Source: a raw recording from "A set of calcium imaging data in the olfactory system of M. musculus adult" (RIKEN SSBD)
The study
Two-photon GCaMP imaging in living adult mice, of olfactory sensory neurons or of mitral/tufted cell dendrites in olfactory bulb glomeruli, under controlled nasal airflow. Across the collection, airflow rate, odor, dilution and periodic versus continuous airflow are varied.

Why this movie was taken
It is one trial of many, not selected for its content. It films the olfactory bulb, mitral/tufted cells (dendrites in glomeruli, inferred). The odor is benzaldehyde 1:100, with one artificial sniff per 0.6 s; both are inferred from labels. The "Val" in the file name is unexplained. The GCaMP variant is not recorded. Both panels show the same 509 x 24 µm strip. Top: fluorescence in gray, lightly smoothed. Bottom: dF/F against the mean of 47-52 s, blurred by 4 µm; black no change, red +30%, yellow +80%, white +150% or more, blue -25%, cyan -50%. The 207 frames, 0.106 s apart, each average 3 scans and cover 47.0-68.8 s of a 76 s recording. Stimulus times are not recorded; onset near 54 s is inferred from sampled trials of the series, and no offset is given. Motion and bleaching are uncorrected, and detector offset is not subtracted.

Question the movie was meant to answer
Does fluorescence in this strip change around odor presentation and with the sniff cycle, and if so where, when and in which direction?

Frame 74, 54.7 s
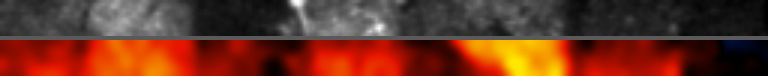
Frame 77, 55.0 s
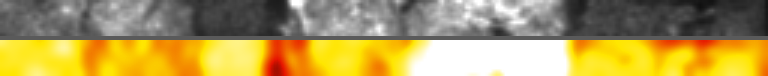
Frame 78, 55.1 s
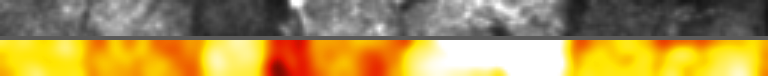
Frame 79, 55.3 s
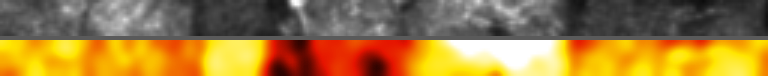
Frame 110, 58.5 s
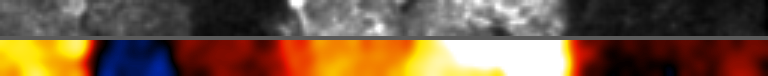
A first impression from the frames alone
The first glomerulus returns from suppression with its sniff phase reversed and its swing enlarged. Seen: before odor, the first glomerulus cycled weakly and peaked about 0.05 s after the second. It lost its rhythm during odor and stayed near 28% below its mean. By 68.5-68.8 s it swings about 30 points, roughly twice its earlier size, and peaks about 0.25 s before the second, at the same 0.60 s period. Inference: a lasting change in the excitation-inhibition balance, or a shift from one output-cell class to another, may reset when this glomerulus fires in the sniff. Known from other work: mitral and tufted cells prefer different sniff phases. A neighboring glomerulus recovers its old phase, so the timing change looks local. Caveat: the region near the dendrite suggests a small late drift, so movement could contribute an out-of-phase component.

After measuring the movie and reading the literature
A glomerulus returns half a sniff off
In one recording of a mouse's smell centre, one patch of nerve-cell branches that pulsed almost together with its neighbour before an odor fell nearly silent afterwards and then came back pulsing about half a sniff out of step, with larger swings.

What could not be tested comes first: there is one trial, no companion movie, no airflow trace, no no-odor control, no reference channel, and the clip stops at 68.8 s while the rhythm is still growing. The event is seen; its cause and generality are untested.

Glomeruli pulse with air passing through the nose even without odor (established). Before odor, the first glomerulus, G1, pulsed weakly, 24-80 ms after its neighbour G2 in 12 of 12 cycles. It rose at odor onset, then sank into suppression and nearly lost its rhythm. From about 65 s the rhythm returned at the same 0.60 s period, but 221-258 ms before G2 in 6 of 6 cycles. That is close to half a cycle. Its last swing is about twice the earlier size. The first reader's observation is confirmed for this one glomerulus.

Processing is an unlikely cause. Averaging three scans, blur, gamma and the dF/F baseline act alike on both glomeruli and cannot reverse one; the excerpt limits only the end state. A synthetic rhythm at the old phase stays at the old phase after my detrending, and 52 of 52 blocks in G1 show the reversal. The dendrite is steady. Against this, the G1 window shows 0.45 um apparent vertical motion late, so a small focal contribution remains possible.

The first reader called the timing change local. It is not. Phase moved by more than 60 ms in 9 of 9 columns of G3, 12 of 12 at the right and 6 of 6 in G1, but in 0 of 6 of G2 and 0 of 6 in the dark gap beside it; the pre-odor null is 0 of 48. These columns are few regions, not independent samples. G1's reversal is the clearest, with the shift nearest half a cycle.

The preferred cause is a glomerulus-specific phase reset outlasting the odor. The rhythm returns already at its new phase and looks like brief rises (2.2% of symmetric surrogates). Against it, the faint in-odor ripples began reversed but slid towards zero lag by 59 s, so a continuous reversed phase is not shown. Inhibition was not measured, and a glutamate-imaging paper ties most suppression to reduced excitation. A change of output-cell class or sign inversion of input remains open.

The nearest work I opened is a model in which inhibition shifts mitral phase (PMC5179112). What is left as new is the reversal after the odor. The probable source, Iwata 2017, is about odor phase coding by title and could not be read, so I score this as a new case of a known kind.

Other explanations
1. Shift from one output-cell class to another (mitral versus tufted), about 17%. For: published phase difference between classes (PMC10957668). Against: oscillating texture nearly unchanged (r 0.92), though mixed neuropil would hide such a shift. Not tested with cell identity.
2. Same input with inverted net sign, the sniff now inhibiting, about 17%. For: a shift of almost exactly half a cycle. Against: peak-shaped skew (2.2% of symmetric surrogates), weakened by 0.106 s sampling and GCaMP kinetics.
3. Residual odor, altered airflow, or a spontaneous phase change unrelated to odor, about 12%. For: the right-hand region stays about 60% above baseline to the end; no airflow trace or no-odor trial. Against: G2 keeps its period, pre-odor phases are stable (0 of 48 columns), and the shift follows the odor.
4. Movement, focus or bleed-through, about 4%. For: 0.45 um apparent motion in the G1 window. Against: 52 of 52 blocks share the sign and lag, steady dendrite, small brightness change on shifting. No reference channel.

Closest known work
Nearest opened: PMC5179112 (passages), a model in which periglomerular inhibition shifts the sniff phase of mitral activity. Same: inhibition-driven phase shift. Different: a simulation of sensory-evoked shifts, with no post-odor recovery in the passages read. Left as new: a reversal seen in one glomerulus after the odor, under continuing sniffs.
Iwata 2017 (no PMC id found; not opened): phase coding of odor identity by title; it may already contain this.
PMC6597857 (passages): artificial inhalation, GCaMP, inhalation-linked suppression, also to clean air; no reversal on recovery in the passages read.
PMC8059884 (passages): M/T calcium suppression nearly always accompanied by reduced glutamate, which speaks against lateral inhibition as the default cause and so against part of my reading.
PMC6367436 (passages): lateral inhibition differs with preferred respiratory phase; no phase switching in the passages read.
PMC13116878 (passages): airflow-driven basal activity; cites Iwata.
PMC10957668 (passages): mitral and tufted cells fire at different respiratory phases.
PMC4672005, PMC3610170, PMC4254087, PMC4672204, PMC3027679 (passages): nothing matching found.

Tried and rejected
Drift and sniff-locked motion of the dendrite: too small. Edge effect: 52 of 52 interior blocks agree. Repeated frames: none. Detrending artefact: synthetic test negative. Slow slip from another period: lag constant over six late cycles. Changed sniff clock: G2 period unchanged. Purely local change: rejected. One reversed phase lasting from odor into recovery: not supported, the in-odor lag slides towards zero. Correction to my first version: the block lags are -284 to -210 ms, and the dark gap, as well as G2, is unshifted. First registration failed on a library argument, replaced in a check. All ten searches used without reaching the probable source paper.

